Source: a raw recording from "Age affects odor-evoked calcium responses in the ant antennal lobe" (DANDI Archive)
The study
The authors image calcium in the antennal lobe of living clonal raider ants (Ooceraea biroi) aged about two weeks (nurse-like) or two months (forager-like), and ask whether odour coding differs with age. Ants receive general odorants, alarm pheromones or paraffin oil solvent; odours are at 3% or 48%.

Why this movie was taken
It is one of many recordings in that collection, not chosen for what it shows. A 61-day-old worker (ant4, 11 January 2023; line B with ie1-DsRed, ObirOrco-QF2, 15xQUAS-GCaMP6s) was given 3% isopropanol, a general odorant, triggered from 2.4 to 7.4 s. GCaMP6s reports calcium in Orco-positive olfactory sensory axons in the glomeruli. Right antennal lobe; up is lateral, right anterior, though the picture may be rotated or mirrored. Top row: mean of 4 planes 25-70 µm deep; bottom: 4 planes 85-130 µm. Left: fluorescence. Right: dF/F against the first 3 volumes (dark grey none, brighter a rise, black a fall). 40 two-photon volumes, 1.21 s apart, 0-47.18 s; 0.385 µm per pixel. Only 8 of 33 planes are used, so some glomeruli are missed. Planes are aligned in x and y only; depth shifts can cause mottling or flicker, and bleaching is uncorrected.

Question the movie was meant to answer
Does calcium in the lobe change around the isopropanol stimulus, and if so where and when, as distinct from movement or bleaching?

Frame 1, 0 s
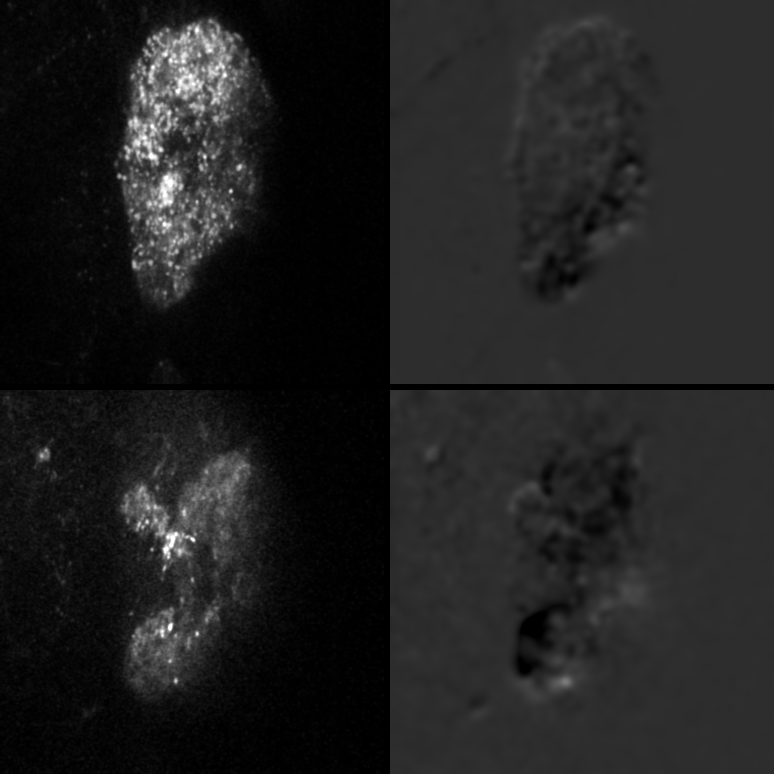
The antennal lobe is the ant's first olfactory relay. Sensory neurons in the antenna send axons into it, and in insects generally axons carrying the same receptor converge on one glomerulus, where they synapse onto projection neurons and local interneurons. Here Orco-positive axons carry GCaMP6s, so the signal reports calcium in the sensory input, not in the lobe's output neurons. When an odour opens receptor-Orco channels, spikes reach the terminals and calcium enters them; a general odorant such as isopropanol would be expected to recruit a limited set of glomeruli. The test is which of these, if any, respond at 3%.

The odour has not yet been triggered, so the axons show resting fluorescence. They fill the superficial lobe as a dense, punctate neuropil, probably many packed terminals and varicosities, while the deeper planes cut separate glomerular clusters linked by brighter strands that are probably axon bundles.

The lobe already looks uneven in dF/F: the deep cluster farthest from the lateral side has a strong fall along one edge and a small rise along another. Such paired, opposite edges point to the tissue shifting during the three baseline volumes rather than to calcium, so later changes at these borders need caution.

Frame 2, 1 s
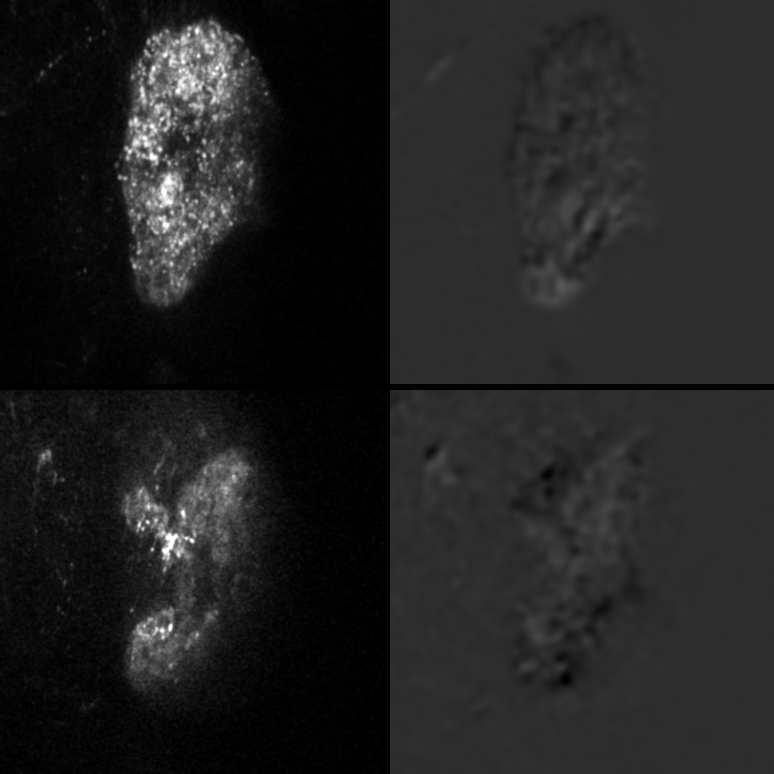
The sensory axons are still at rest, since the odour valve has not yet been triggered, and most of what changed in this second is best explained by the lobe moving in depth. In the deep cluster farthest from the lateral side, the strong fall along one edge has gone, and the small patch that had risen at its far end now reads slightly low. The tip of the superficial neuropil on the same side has likewise gone from a fall to a faint rise.

The anatomy of that deep cluster changed with it: its bright varicosities now form an arc where they had been scattered. A different slice of tissue would do this; a calcium rise would be expected to brighten the same terminals in place. A thin beaded process outside the superficial lobe is more ambiguous, because it brightened along the course it already had. Refocusing could do that, but so could a brief spontaneous calcium rise in that fibre, before any odour. Because this volume is itself part of the baseline, opposite deviations are also partly built in, so this gives a sense of how large a movement artefact can be here.

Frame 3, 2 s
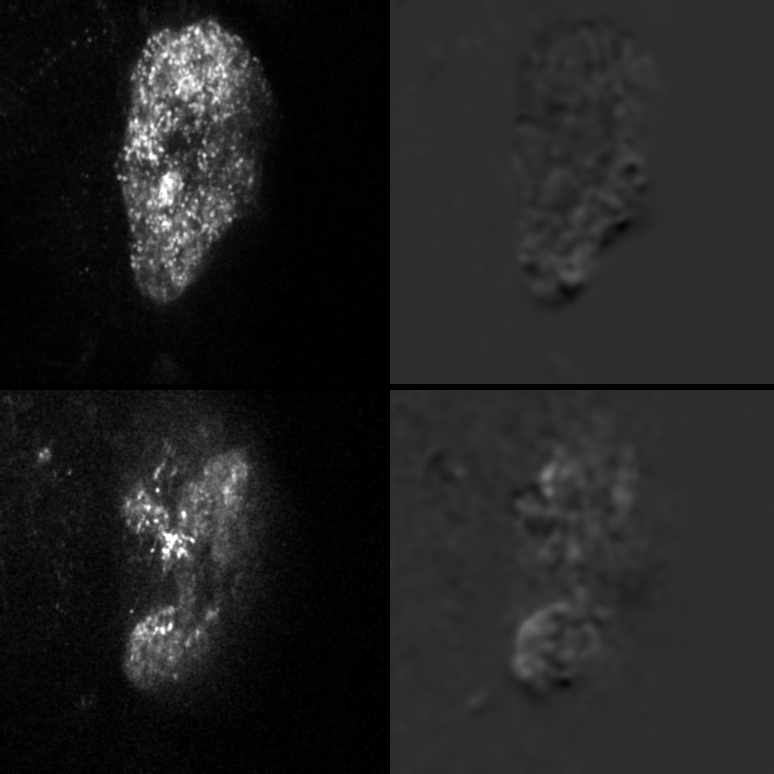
The sensory axons show no convincing odour response yet. This third volume is timed almost exactly at the valve trigger, so odour has had little or no time to reach the antenna. The lobe has instead probably shifted again. The deep cluster farthest from the lateral side now has a crescent of raised signal along one rim and a small fall at its medial edge, and its outline is fuller, with the arc of bright varicosities partly broken up. The superficial neuropil above it reverses at its tip, from a faint rise to a fall along the border.

Among the more lateral deep clusters, beaded axon strands have come into view where the signal was low a second ago, while the thin process outside the superficial lobe has faded again. Gains and losses at edges, with different fibres appearing, fit a new depth better than calcium entering terminals. Because this volume completes the baseline, any very early response would also be partly subtracted from later dF/F.

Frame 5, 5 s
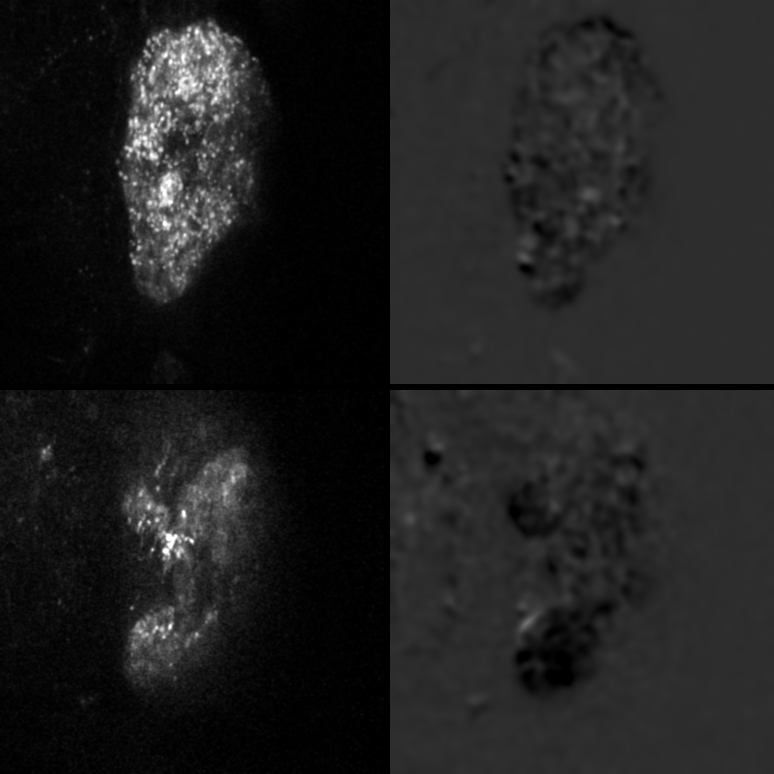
The sensory axons show no clear isopropanol response about 2.4 s after the trigger. The main change is a loss of signal, and movement probably explains most of it. In the medial deep cluster, stripes of rise and fall at 4 s gave way within one volume to a fall over most of the cluster, leaving a thin raised rim on its lateral edge. One of the lateral deep clusters darkened too, as did a bright spot well outside the lobe, which kept a faint raised edge. A shift in depth could dim all of these together, whereas bleaching should be more gradual.

True suppression is the rival reading. In other insects, odours can inhibit some receptor neurons, and local interneurons can dampen their terminals, but neither would readily explain the spot outside the lobe.

The superficial axons are only mottled, with a small raised spot in the medial half. If it is calcium entering one group of terminals, it should persist in place while the odour continues.

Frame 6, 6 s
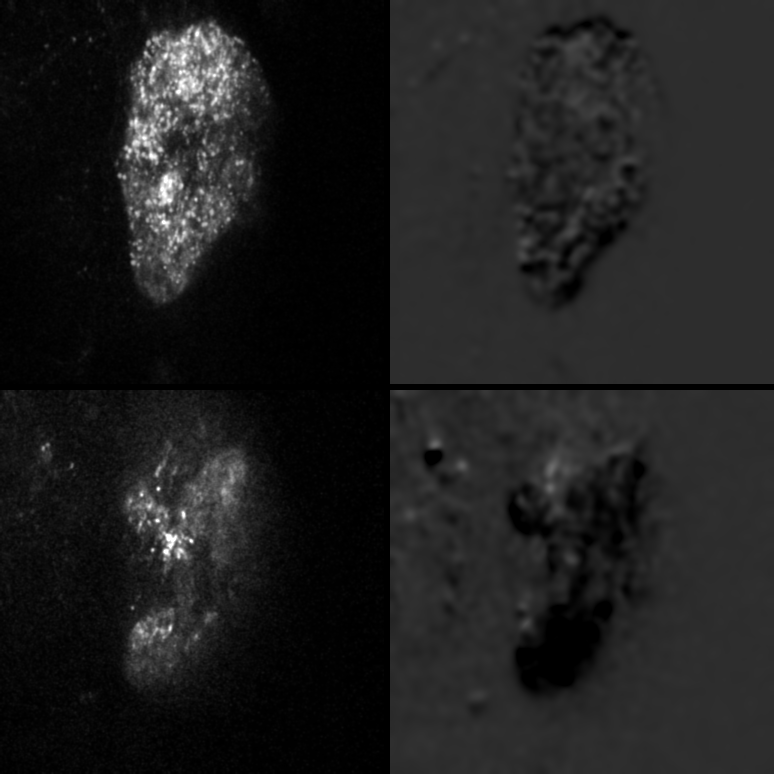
The sensory axons still show no distinct isopropanol response about 3.6 s after the trigger, with the odour still on. Instead, the loss of signal has deepened and spread. The medial deep cluster, now about 30% below baseline, falls almost throughout, its raised lateral rim reduced to small spots, and the fall extends into both lateral clusters. The superficial neuropil has also dimmed along its anteromedial border. The small raised spot there has not persisted, so it was probably not sustained calcium entry into one glomerulus.

The clearest rise lies between the lateral deep clusters, where thin axon strands have become sharper, while separate bright varicosities appear in the adjoining cluster. The same strands were at least as raised at 2 s, when odour had barely had time to arrive, so their return now is weak evidence for a response. Together with the still-displaced spot outside the lobe, this favours a continuing drift in depth. Spiking in those axons could also brighten them, but would not explain the other changes. Odour-driven inhibition of the medial cluster remains possible; recovery after the odour ends would be suggestive, but only if the anatomy stayed steady.

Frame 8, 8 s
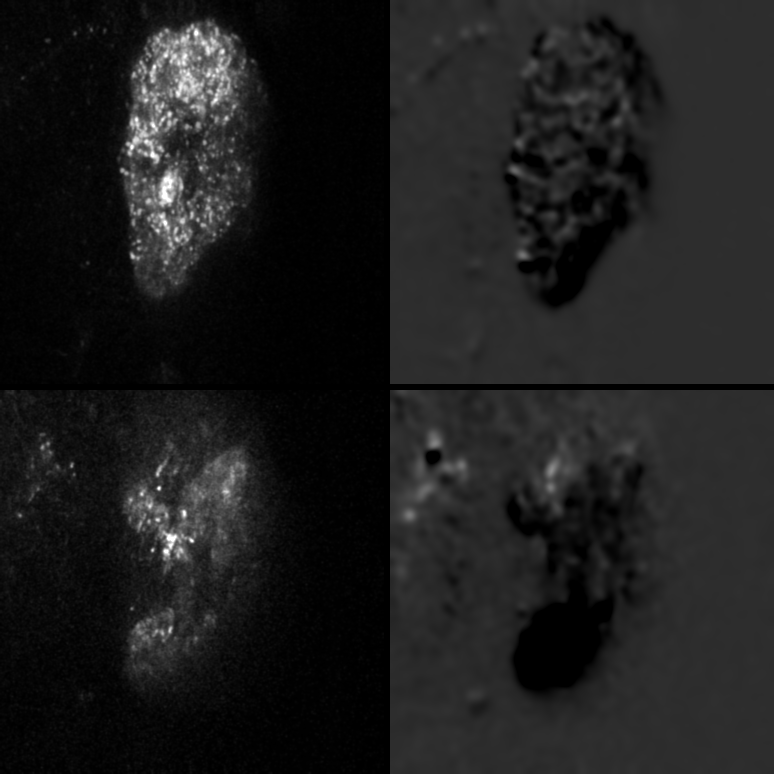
Within the lobe, the sensory axons still give no clear isopropanol response, although the odour was on until about 1 s before this volume. Posterior to the lobe, however, calcium has probably risen in a branched, beaded fibre. Only faint spots marked it at 5-6 s; it brightened along its length at 7 s and now stands at more than twice its resting brightness. The rise was under way before the superficial lobe made its large shift in this volume, so that shift cannot be the whole cause. In another recording of this ant with the same odour, a matching branch brightened during the odour while the lobe stayed steadier. The fibre may be a sensory axon or another labelled neuron; nothing here identifies it.

The lobe itself is still moving. The superficial anteromedial border suddenly darkened and the visible edge drew inward, with coarse mottling across the rest, which fits a shift in depth, perhaps because the ant moved its muscles or pumped haemolymph. The medial deep cluster now falls throughout, to little more than half its baseline. It has not recovered, but GCaMP6s is slow, so inhibition cannot be excluded yet. The lateral deep clusters partly regained signal at 7 s, while the odour was still on, then dimmed again; that course does not follow the stimulus.

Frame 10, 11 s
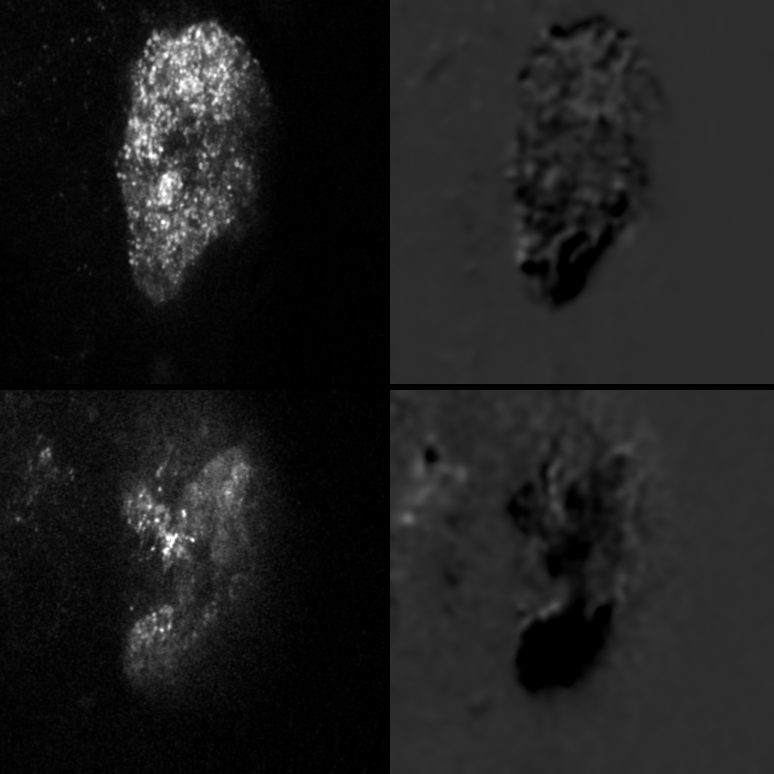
Within the lobe, the sensory axons still show no isopropanol response about 3.6 s after the odour ended; the lobe has probably moved partway back toward its baseline depth. Little changed at 10 s, then in the next volume several unrelated places moved toward baseline together. The fall along the anteromedial border of the superficial neuropil broke into a narrower band, the mottling softened, the axon strands between the lateral deep clusters lost most of their rise, and the spot outside the lobe was less displaced. Calcium leaving terminals would not explain the spot or the returning border.

The branched fibre posterior to the lobe did not follow that return. It is fading only gradually from its 8 s peak and is still about twice as bright as at rest, as expected if calcium is clearing and the slow GCaMP6s is decaying. This makes it the best candidate so far for activity linked to the odour, although it lies outside the lobe.

The medial deep cluster has regained only a thin raised rim on its lateral edge and still falls through its interior. This neither proves nor excludes inhibition, since the tissue has not stayed steady and bleaching may contribute.

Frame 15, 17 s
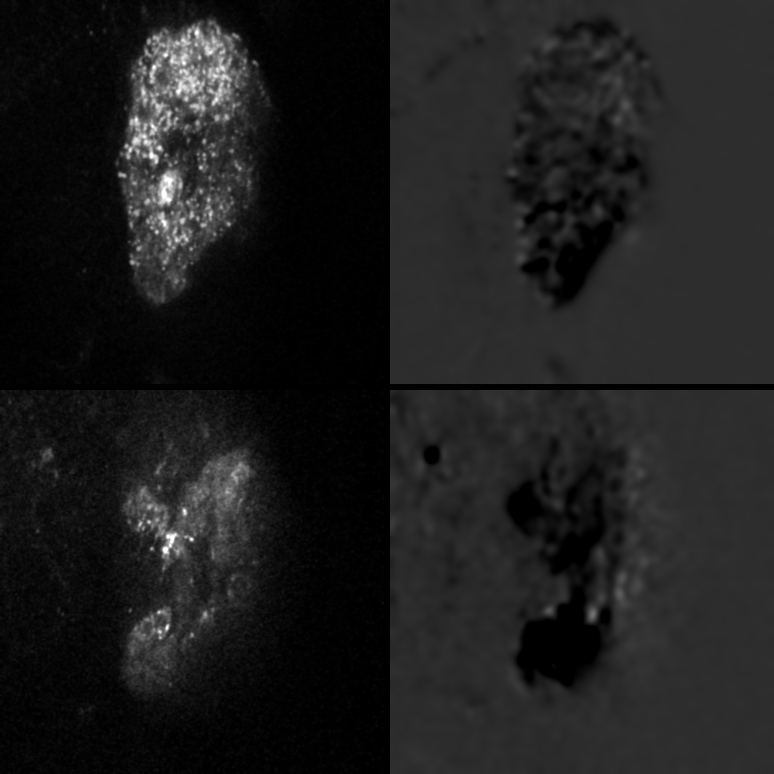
The branched fibre posterior to the lobe has gone quiet again: it faded from 12 s and was back near its resting brightness by 16 s, about 8 s after the odour ended. One rise that starts during the odour and decays after it is what a calcium response would look like, but a single trial cannot show that isopropanol rather than airflow or the ant's own movement caused it.

Within the lobe, the sensory axons are probably being carried through the imaged depths again, so the partial return at 11 s was not a lasting recovery. The strands between the lateral deep clusters and the lateral rim of the medial cluster rose slightly at 12-13 s, then faded. By 16-17 s the posterior lateral cluster had darkened, while small raised spots appeared anterior to the medial cluster, along a beaded strand. Varicosities at the medial cluster's lateral end now form a loop, and a faint ring, possibly a glomerulus edge, shows anterior to it. In the superficial lobe, the anteromedial fall has broadened again.

The medial cluster's fall has outlasted GCaMP6s's usual decay, making brief odour inhibition less likely; lasting inhibition or bleaching could still contribute.

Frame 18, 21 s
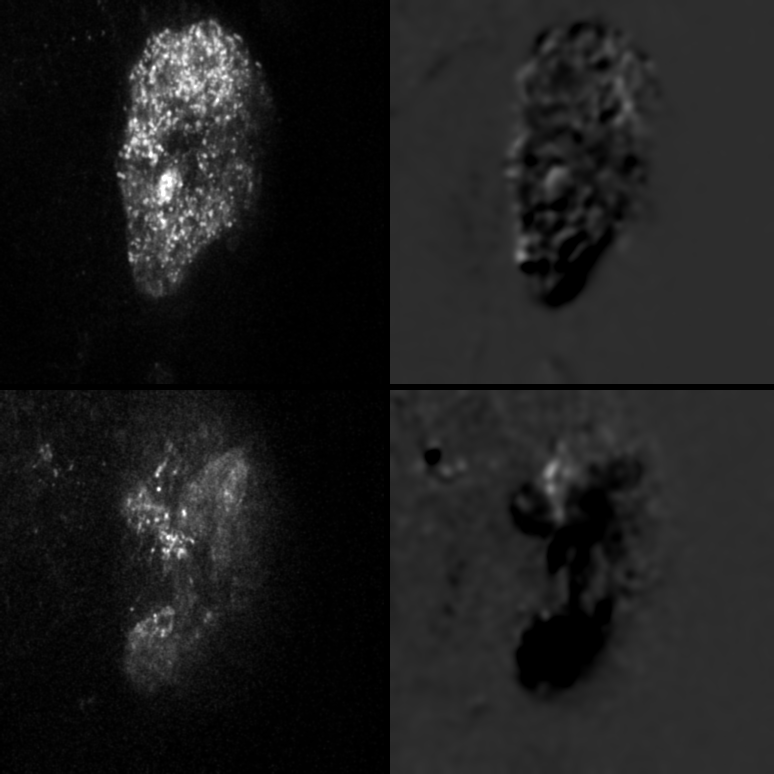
The sensory axons show no change that can be tied to isopropanol, now about 13 s after the odour ended; the lobe has probably stepped to another depth. Little moved at 18 s, but by 19 s the strands between the lateral deep clusters had risen and sharpened into a beaded process running laterally, and this held at 21 s. Meanwhile the raised spots anterior to the medial cluster vanished, its loop of varicosities broke into separate points, and the faint ring was lost. These strands also rose at 6 s with odour on, so their return without it weakens that rise as a response. Spontaneous spiking could brighten them, but not explain the exchange of structures elsewhere.

In the superficial lobe, the bright terminal cluster now reads slightly raised, alongside a thin rise on the posterior border and a fall anteromedially. That pattern suggests displacement, although spontaneous calcium entry into this cluster remains possible. The medial cluster's fall persists.

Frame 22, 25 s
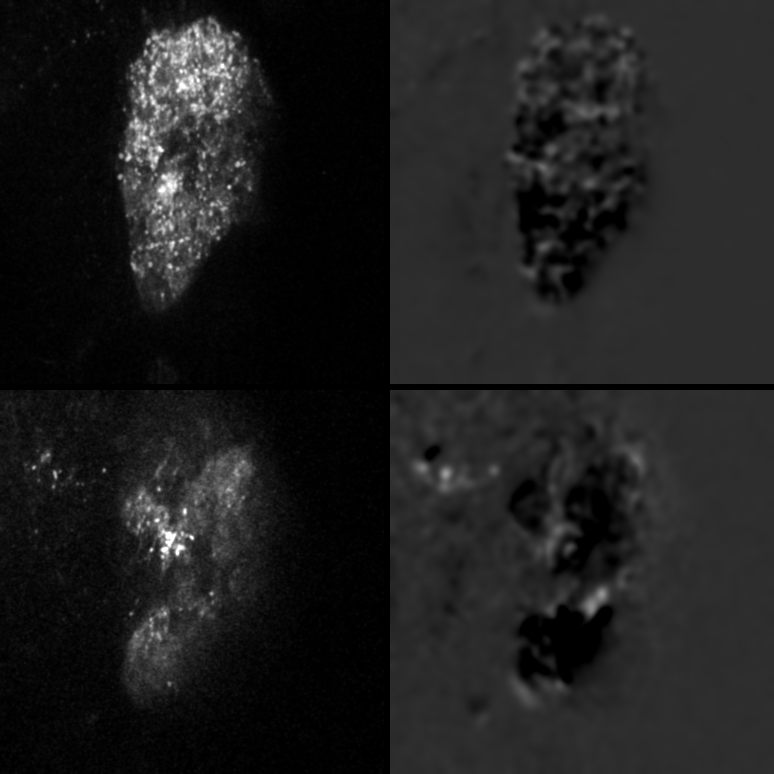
The sensory axons again show no change that can be tied to isopropanol, about 18 s after the odour ended; instead, the lobe probably moved abruptly to a new depth and stretched or slid medially. The strands between the lateral deep clusters lost most of their rise by 22 s, and little else moved until small raised patches appeared near the medial cluster at 24 s.

Then, within one volume, the superficial neuropil reached further medially, its anteromedial fall broke up, and its posteromedial part darkened. A fine beaded fibre came into view across it, while the bright terminal cluster blurred and lost its slight rise. Spots outside the lobe brightened together, but in a different pattern from the branched fibre that had lit up around the odour. That fibre stayed dim through this shift, one of the largest so far, which strengthens the view that its earlier rise was calcium and not refocusing.

The medial cluster's fall also broke up posteriorly, with raised signal at its medial rim and beyond its anterolateral edge. Bleaching would not reverse this way, so displacement probably accounts for much of that loss. Varicosities lateral to it brightened too; local calcium entry is possible, but the timing fits the shift.

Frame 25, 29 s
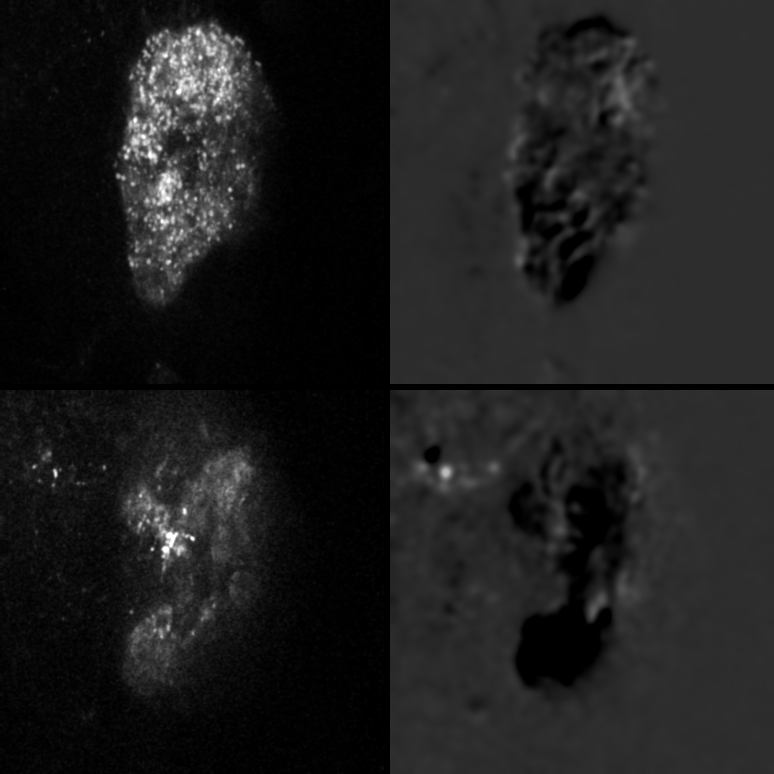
The sensory axons still show no change that can be tied to isopropanol, about 22 s after the odour ended; the lobe has probably slipped back from the depth it reached at 25 s. It held fairly steady through 28 s, while the medial cluster's patchy fall slowly filled in and the medial tip of the superficial neuropil drew back. Then, within one volume, that cluster fell throughout and lost its raised medial rim. Its rapid change in both directions without odour strengthens displacement over lasting inhibition as the main cause, though bleaching may add to it.

The same step drew in the superficial neuropil at its lateral end, and the fine beaded fibre faded. Anterior to the medial cluster, a beaded strand sharpened and a faint rounded profile became clearer, perhaps the glomerulus edge glimpsed at 17 s.

Superficial axons in the anterolateral lobe now read raised. Spontaneous calcium entry is possible, but the simultaneous fall along the nearby lateral border makes movement more likely.

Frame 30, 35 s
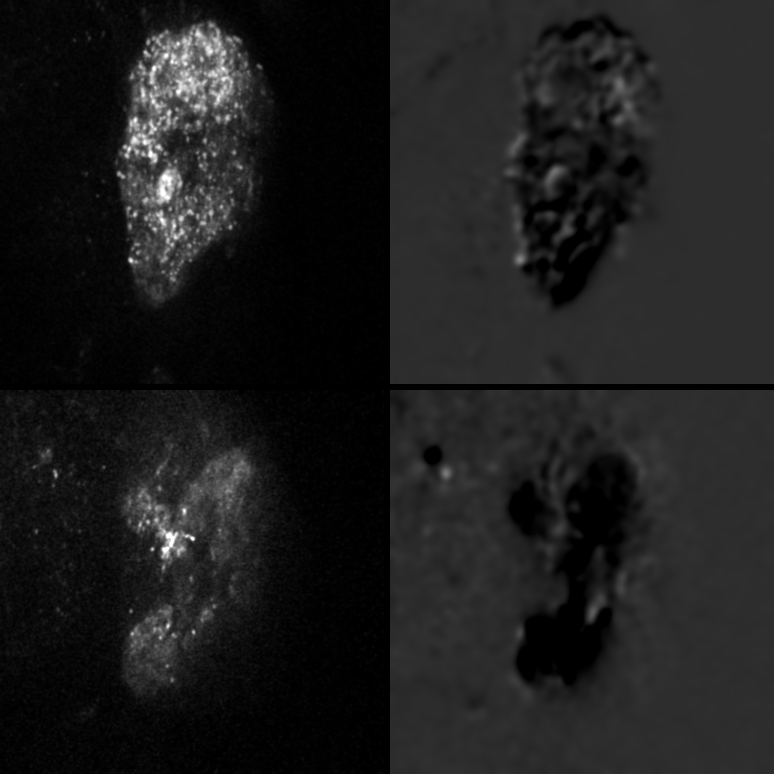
The sensory axons still show no change that can be tied to isopropanol, about 28 s after the odour ended; the lobe has probably moved out of its 29 s depth and partly returned. At 30-31 s the medial cluster fell almost uniformly and the raised strand on its anterolateral edge disappeared. From 33 s that strand rose again, and by 35 s small gaps and a faint posterior rim broke the cluster's fall. The faint rounded profile anterior to it, clear again at 34 s, is still just visible, so it is probably a stable structure, perhaps one glomerulus, that comes in and out of focus.

The anterior lateral cluster has not recovered; its fall has filled into a rounded patch, to which bleaching may add. The spots outside the lobe lost much of their rise more gradually, suggesting slow drift beneath the faster shifts.

In the superficial lobe, the bright terminal cluster has sharpened into a compact, probably glomerular profile and reads slightly raised. Spontaneous calcium entry is possible, but its dark surround and earlier reappearances favour refocusing.

